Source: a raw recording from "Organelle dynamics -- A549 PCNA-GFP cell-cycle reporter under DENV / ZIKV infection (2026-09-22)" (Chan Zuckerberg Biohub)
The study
A549 human lung adenocarcinoma cells, endogenously tagged with PCNA-GFP, were left uninfected (well C2) or infected with dengue (C3) or Zika virus (C4) at MOI 5, with 28 fields per condition and 70,000 cells seeded per well. The collection was made to follow the cell cycle and cell state in live cells with and without infection. Fields of one well can overlap and are not independent replicates.

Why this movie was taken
It is one field of the Zika condition, not selected for any event. Left panel: PCNA-GFP (white), a reporter of DNA replication foci in S phase, shown as a projection that may not span the full cell depth, reduced in size, gamma 0.55; the brightest parts can saturate. Right panel: label-free phase of the same field, one plane. No channel shows which cells are infected. There are 91 frames, 30 min apart, from 3 h to 48 h after infection, at 0.227 µm per pixel. Virus was added before filming began. Contrast is fixed across the listed movies; bleaching, drift and focus are not corrected.

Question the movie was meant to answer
How do the PCNA signal, cell-cycle behaviour and appearance of cells in a Zika-exposed culture behave over this period, if they change at all?

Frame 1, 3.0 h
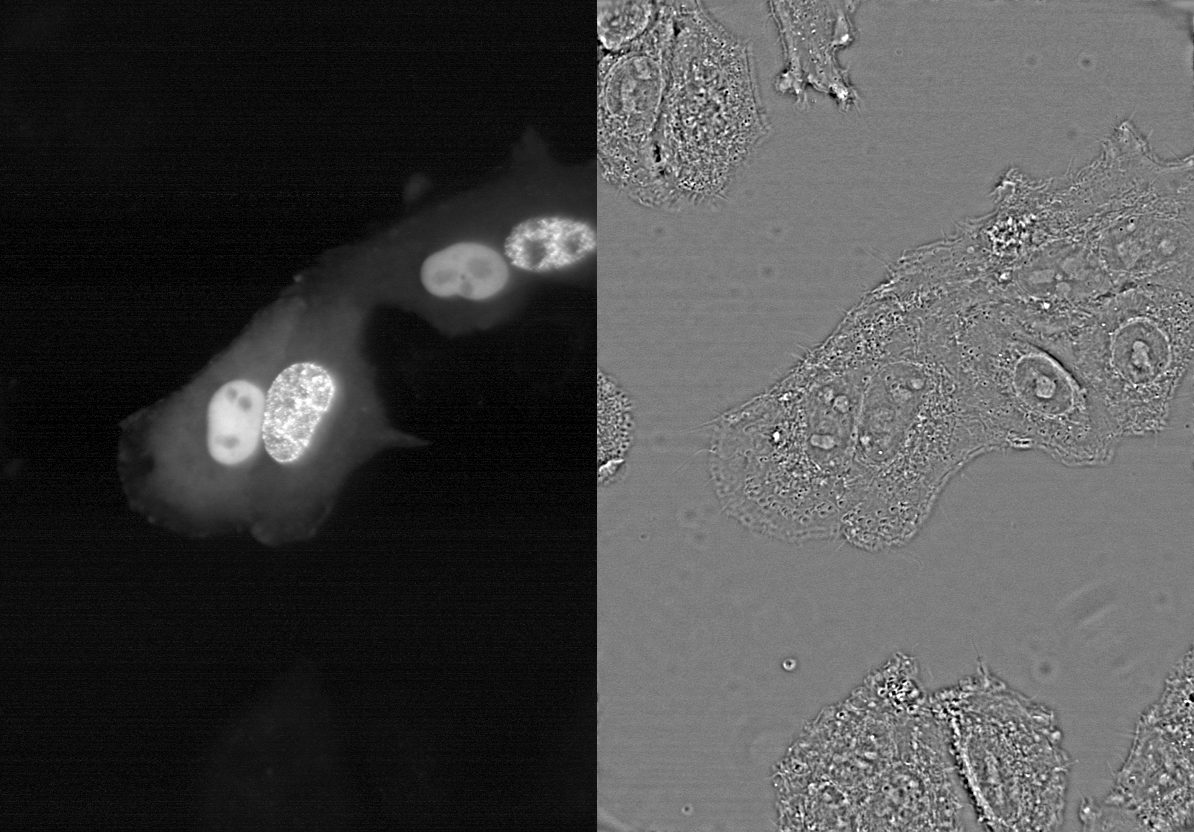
These are A549 lung adenocarcinoma cells spread in small epithelial islands, and the experiment asks whether exposure to Zika virus changes how they replicate DNA, divide and survive. PCNA is the sliding clamp that holds DNA polymerase on its template. In G1 and G2 it is spread through the nucleoplasm, and in S phase it gathers at replication sites, so its pattern reports cell-cycle position. Zika is an RNA virus that copies its genome on remodelled ER membrane in the cytoplasm, so any effect on the nuclear clamp would probably be indirect.

At 3 h the culture looks healthy and unsynchronised. In one island, two nuclei are replicating DNA, with PCNA in many foci throughout the nucleoplasm but not in the nucleoli, a pattern typical of early to mid S phase. Their two neighbours have smooth nuclear PCNA with dark nucleoli, so they are in G1 or G2; a single frame cannot say which. The phase image shows further cells with intact nuclei and little or no PCNA-GFP, including two in the same island. They probably lack appreciable tagged protein, so their cycle phase is unreadable here. The cells are flat and attached, with clear nucleoli and granular cytoplasm. Other work places 3 h at or just after viral entry, before much viral protein accumulates, and nothing here identifies infected cells.

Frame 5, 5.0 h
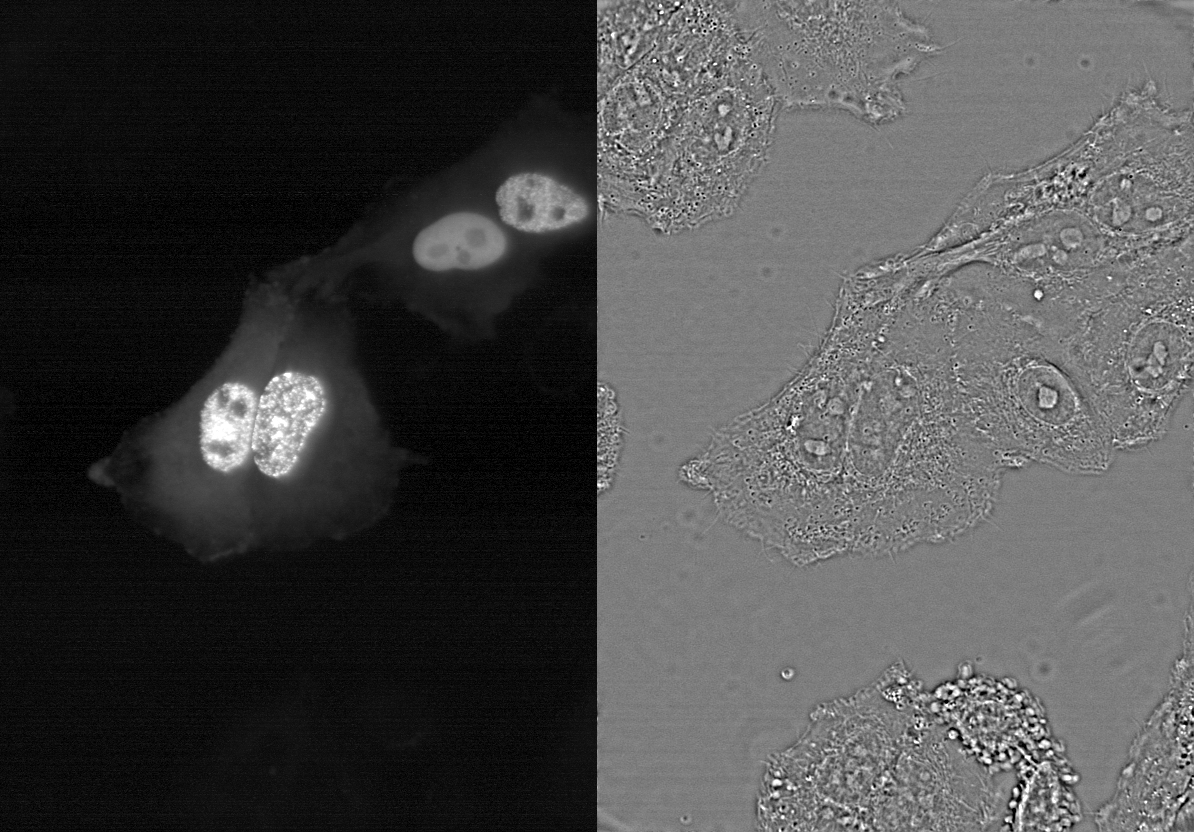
The culture is still cycling: one cell starts DNA replication and another appears to divide. In the nucleus that was smooth at 3 h, beside the replicating neighbour, PCNA becomes uneven by 3.5 h and gathers into bright foci by 4 h. Clamps are being loaded at newly fired origins, so this cell was in late G1 at 3 h, which settles the earlier G1-or-G2 question for it. The other smooth nucleus stays smooth, still unassigned. Both nuclei already in S phase keep their foci; those in the neighbour look somewhat coarser, probably as replication moves to later domains.

In the lower island, a cell with almost no PCNA-GFP is flat at 3.5 h, round with retraction fibres at 4 h, and replaced by two adjoining, blebbing bodies at 4.5 h. This fits mitosis and cytokinesis, when cortical blebbing is common; respreading would rule out apoptosis. Neither S-phase entry nor this apparent division shows a block, though these cells' infection status is unknown.

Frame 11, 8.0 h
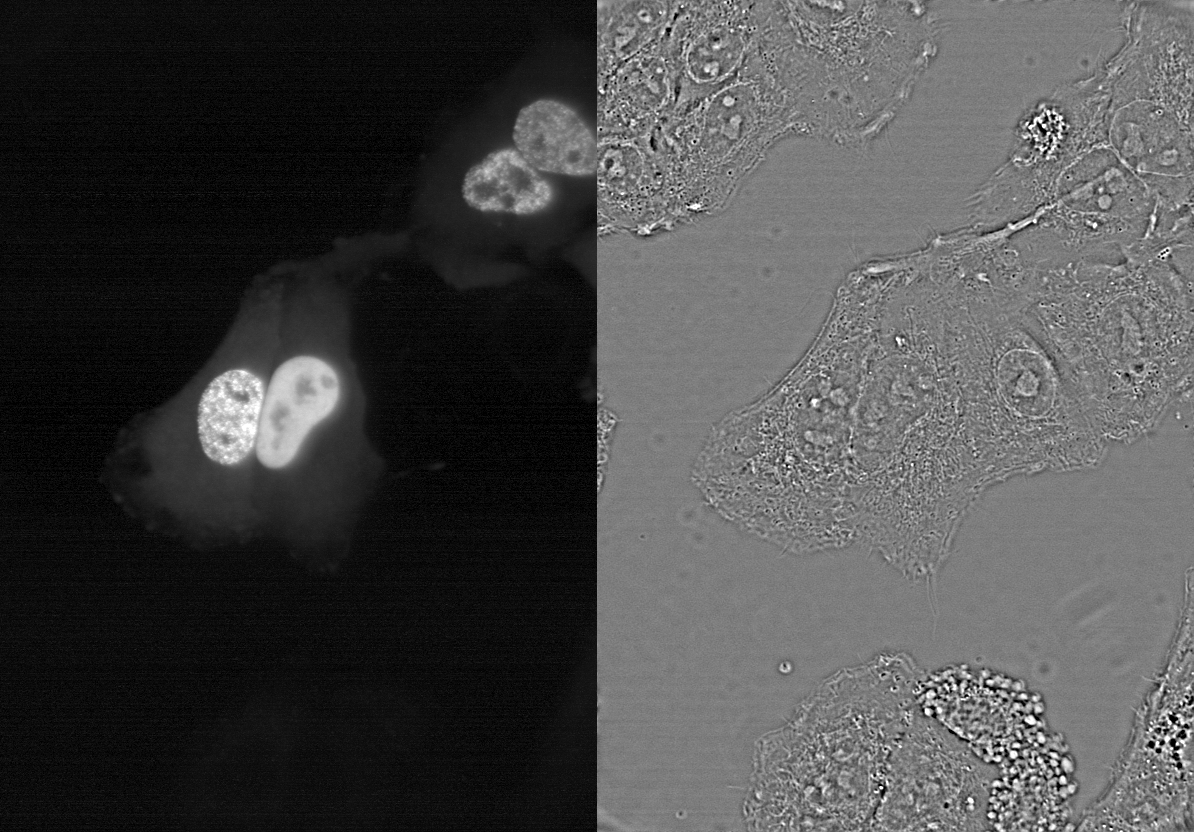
The replication programme keeps running, with one cell finishing S phase as another enters it. In the touching pair, the cell further into S phase gathers its PCNA into fewer, larger foci by 6.5 h, leaving the nucleoplasm dim, as expected for late-replicating heterochromatin. Only scattered foci remain at 7 h, and by 7.5 h PCNA is smooth: clamps have been unloaded and the cell is in G2. Its partner still has many finer foci. The unassigned smooth nucleus becomes mottled at 7 h and forms foci by 7.5 h, so it was in G1; the adjacent nucleus keeps its foci.

In the upper island, two adjoining rounded cells at 6 h are flat again soon after, probably daughters of a division. The lower pair of bodies still blebs after more than three hours, which is long for cells leaving mitosis. Yet both stay attached at full size, neither fragments, and one keeps an oval nucleus, so two living daughters with prolonged cortical blebbing fit better than death. What sustains the blebbing is unknown.

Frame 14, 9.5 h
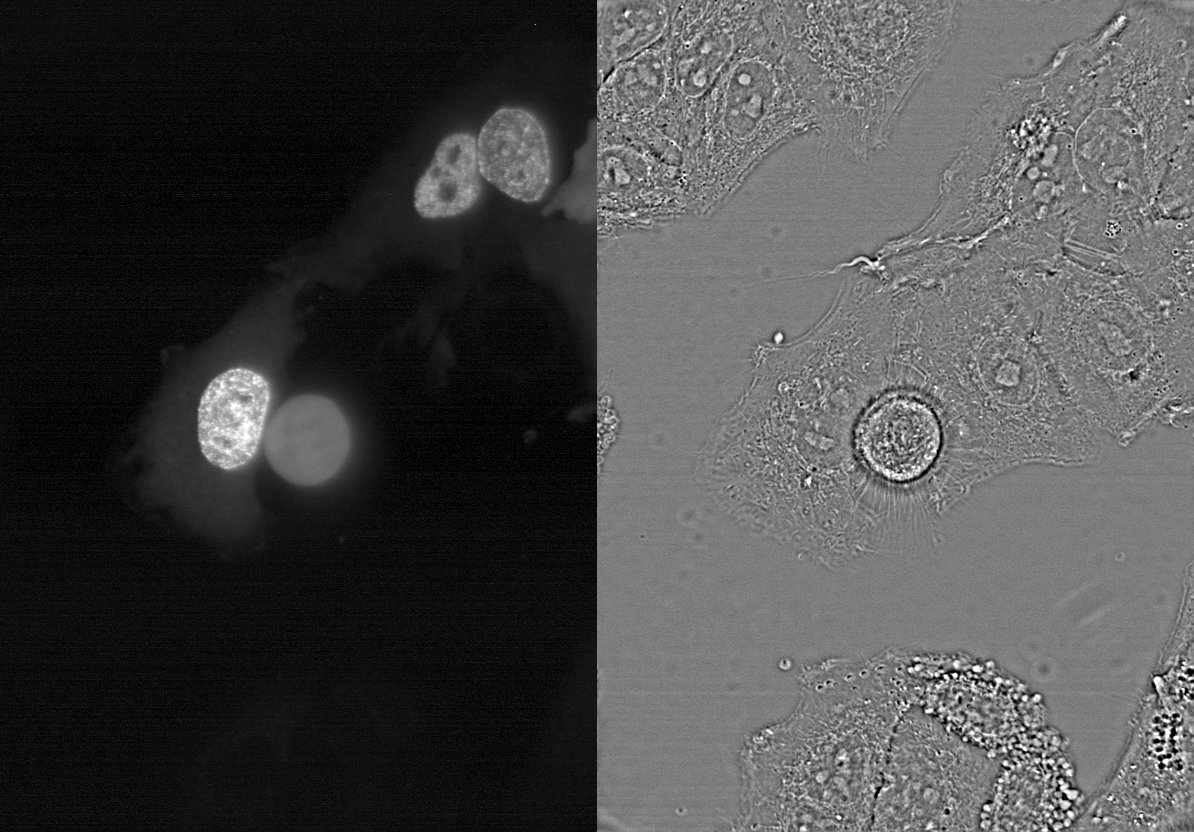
The cell that finished replicating at 7.5 h has now entered mitosis. Its nucleus stays smooth through 8.5 h, and at 9 h it is more compact with fading nucleoli, probably prophase. By 9.5 h the cell is a sphere anchored by retraction fibres, and PCNA fills it evenly at lower brightness. Nuclear envelope breakdown has let the unbound clamp mix into the cytoplasm, so much of the dimming is probably dilution rather than loss. G2 therefore lasted roughly 1.5 to 2 hours, with no sign of a G2 arrest in this cell. The chromosomes are not clear enough to stage mitosis further.

Its partner remains in S phase, and its foci become coarser and more clustered, consistent with mid S. Of the upper pair, the nucleus that began S phase at about 7 h keeps fine foci, as in early S, while the other, replicating since before filming began, gains foci along its rim and around a nucleolus, a mid-S pattern. The lower daughters still bleb but stay attached and unshrunken, with no sign of fragmentation.

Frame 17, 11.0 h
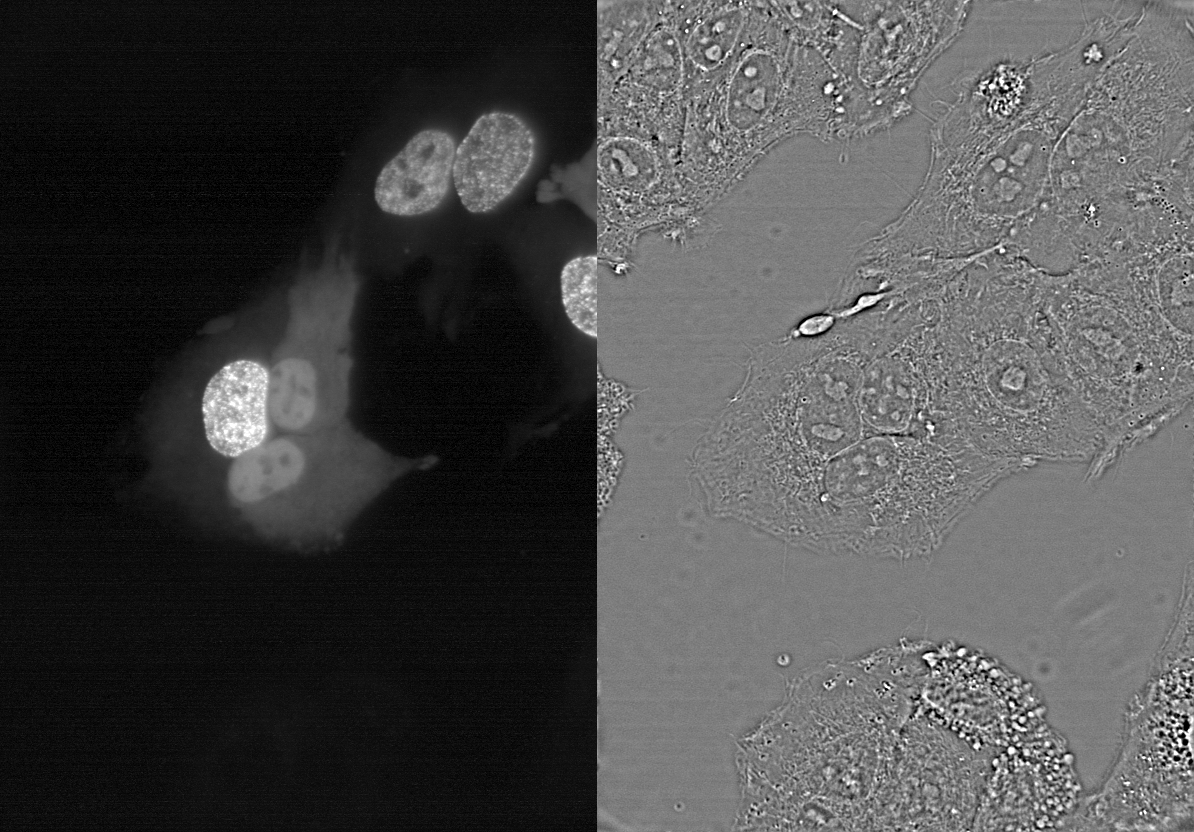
The mitotic cell has divided and its two daughters are rebuilding G1 nuclei. By 10 h they are separate, partly flattened and blebbing at their margins, and PCNA is already slightly higher in each new nucleus than in the cytoplasm. By 11 h the blebs are largely gone, nucleoli are visible and nuclear PCNA is smooth, so envelopes have re-formed and import is under way. Considerable PCNA remains cytoplasmic, probably because import is incomplete. Rounding to division took at most about an hour, giving no sign of mitotic delay.

A second cell, in the upper island and without visible PCNA-GFP, is flat at 9.5 h, constricted and blebbing at 10 h, and flat again by 11 h, which fits another division. Both divisions lose their blebs within about an hour, whereas the lower daughters still bleb after more than six while remaining attached and nucleated. Their cortex is therefore slow to settle after division, for reasons this movie does not show.

The daughters' neighbour is still in S phase after about seven hours, and the upper pair still shows replication patterns.

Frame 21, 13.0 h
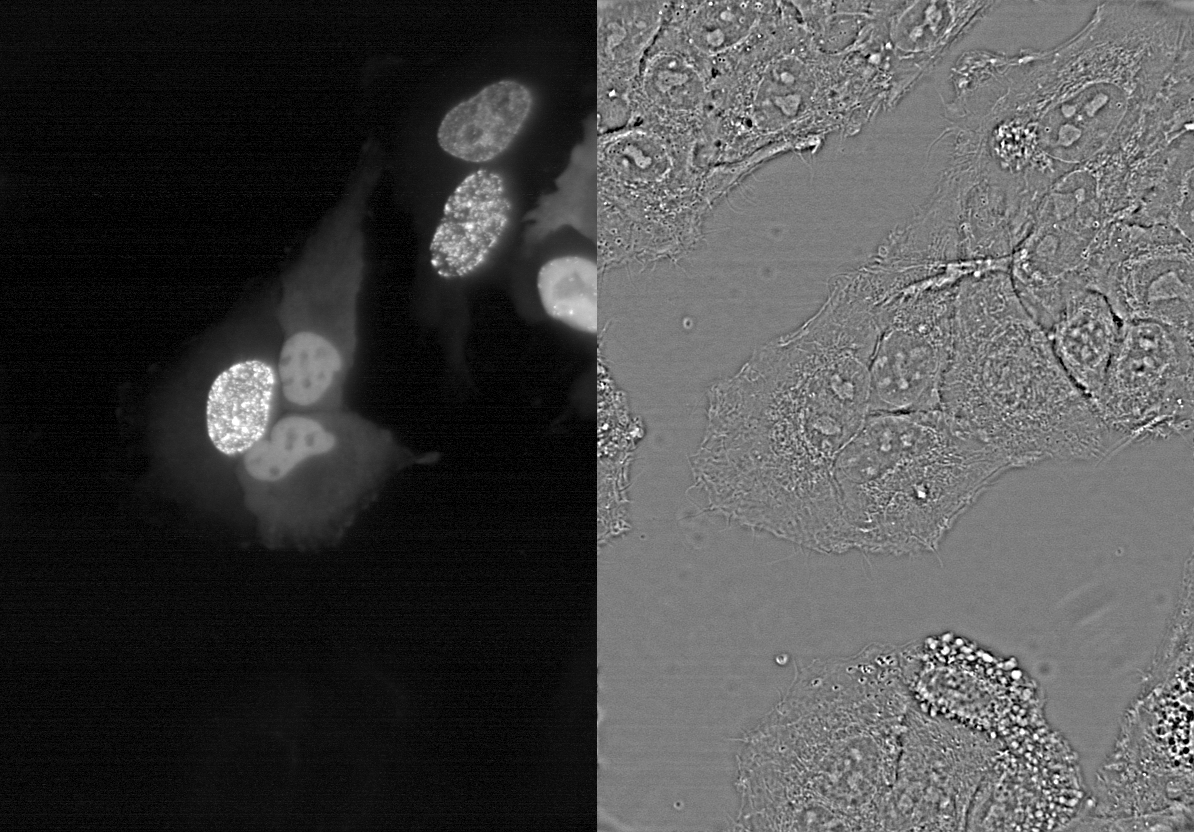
The replication programme keeps advancing, and another cell divides. The PCNA-positive nucleus at the field edge gathers its foci into larger clusters by 12.5 h; at 13 h PCNA is almost smooth, with only a few puncta. Clamps are being unloaded as late S phase ends, a switch taking about half an hour. In the upper pair, the two nuclei slide past each other but keep their order in S phase. The one replicating since before 3 h, now the lower, acquires brighter, coarser foci as it moves toward late S. The one that started at about 7 h, now the upper, has dimmer, finer foci with some along its rim and around its nucleoli, as in mid S.

Nearby, a cell without visible PCNA-GFP retracts by 12 h, is compact and rounded at 12.5 h, and is replaced by two adjoining cells at 13 h. The earlier daughters' nuclei look slightly brighter and their cytoplasm dimmer, consistent with continued PCNA import in G1. Their neighbour is still replicating after about nine hours.

The lower blebbing daughters remain attached, and one retains a clear oval nucleus.

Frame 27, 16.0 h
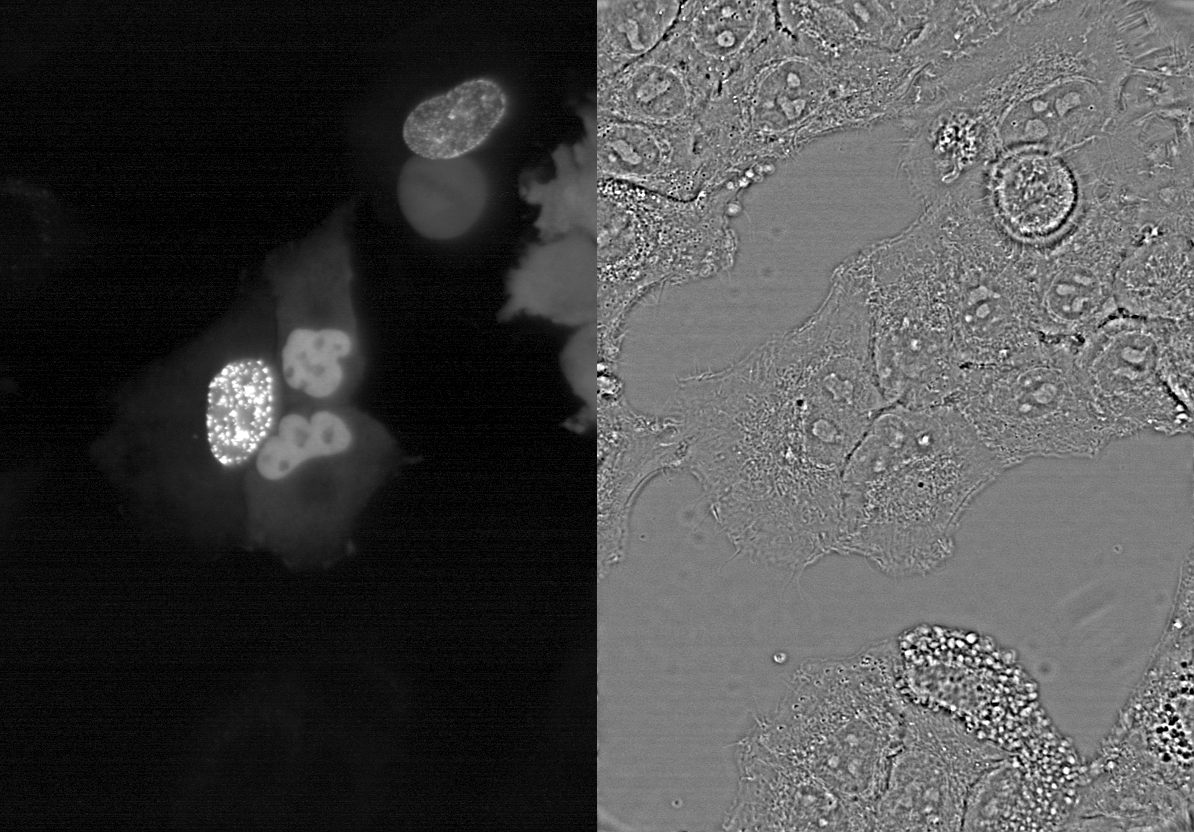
Two more cells finish the path from replication to mitosis, so late S, G2 and mitotic entry still run about 13 to 16 h after exposure, though infection status remains unknown. In the upper pair, the lower nucleus condenses its PCNA into a few large foci by 14 h, becomes smooth at 14.5 h, and has released PCNA through a rounded cell by 16 h. It was already replicating at 3 h, so its S phase lasted more than 11 hours. A faint dark band is probably the chromosome plate. The edge cell, nearly smooth at 13 h, rounds by 15.5 h and is replaced by spreading cell bodies at 16 h, probably daughters. Both G2 phases last roughly 1.5 to 2.5 hours.

The upper partner still has its rim and internal foci, as expected about nine hours into its own S phase. The long-replicating neighbour, now about 12 hours in, has coarser clusters.

The earlier daughters remain smooth, probably in G1, but their nuclei become more indented. Elsewhere, Zika's ER and cytoskeletal remodelling can deform nuclei; crowding or postmitotic shaping could also explain this.

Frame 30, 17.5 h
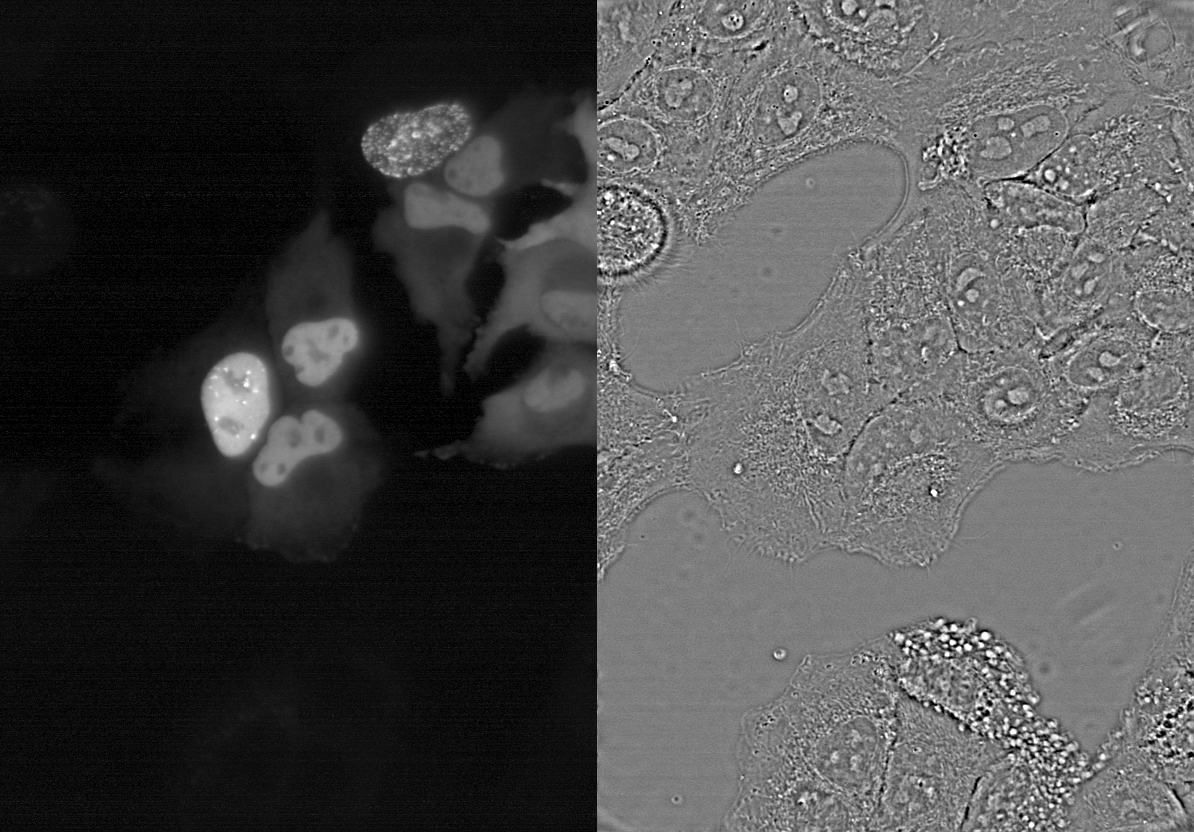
The long-replicating cell beside the earlier daughters now reaches the end of S phase. Its PCNA clusters become fewer and larger by 17 h, as late domains replicate. By 17.5 h the nucleoplasm is bright and smooth apart from a few puncta, because most clamps have left the DNA. S phase therefore took about 13.5 hours and completed without visible arrest. Uninfected cells in companion fields took about as long, so this length is no sign of infection.

The rounded upper cell has divided. By 16.5 h it is two spreading daughters with small nuclei already enriched in PCNA, and by 17.5 h these nuclei are larger and brighter, with faint nucleoli, so PCNA import and nuclear expansion take about an hour. The two daughters of the edge cell also regain PCNA-filled nuclei, but theirs are crescent-shaped beside a PCNA-poor zone, and much PCNA stays cytoplasmic. The upper neighbour remains in S phase with sharper foci.

The older daughters stay smooth, probably in G1 after more than seven hours, with nuclei still lobed. At the opposite edge, another cell has rounded by 17 h, probably entering mitosis. The lower blebbing daughters persist.

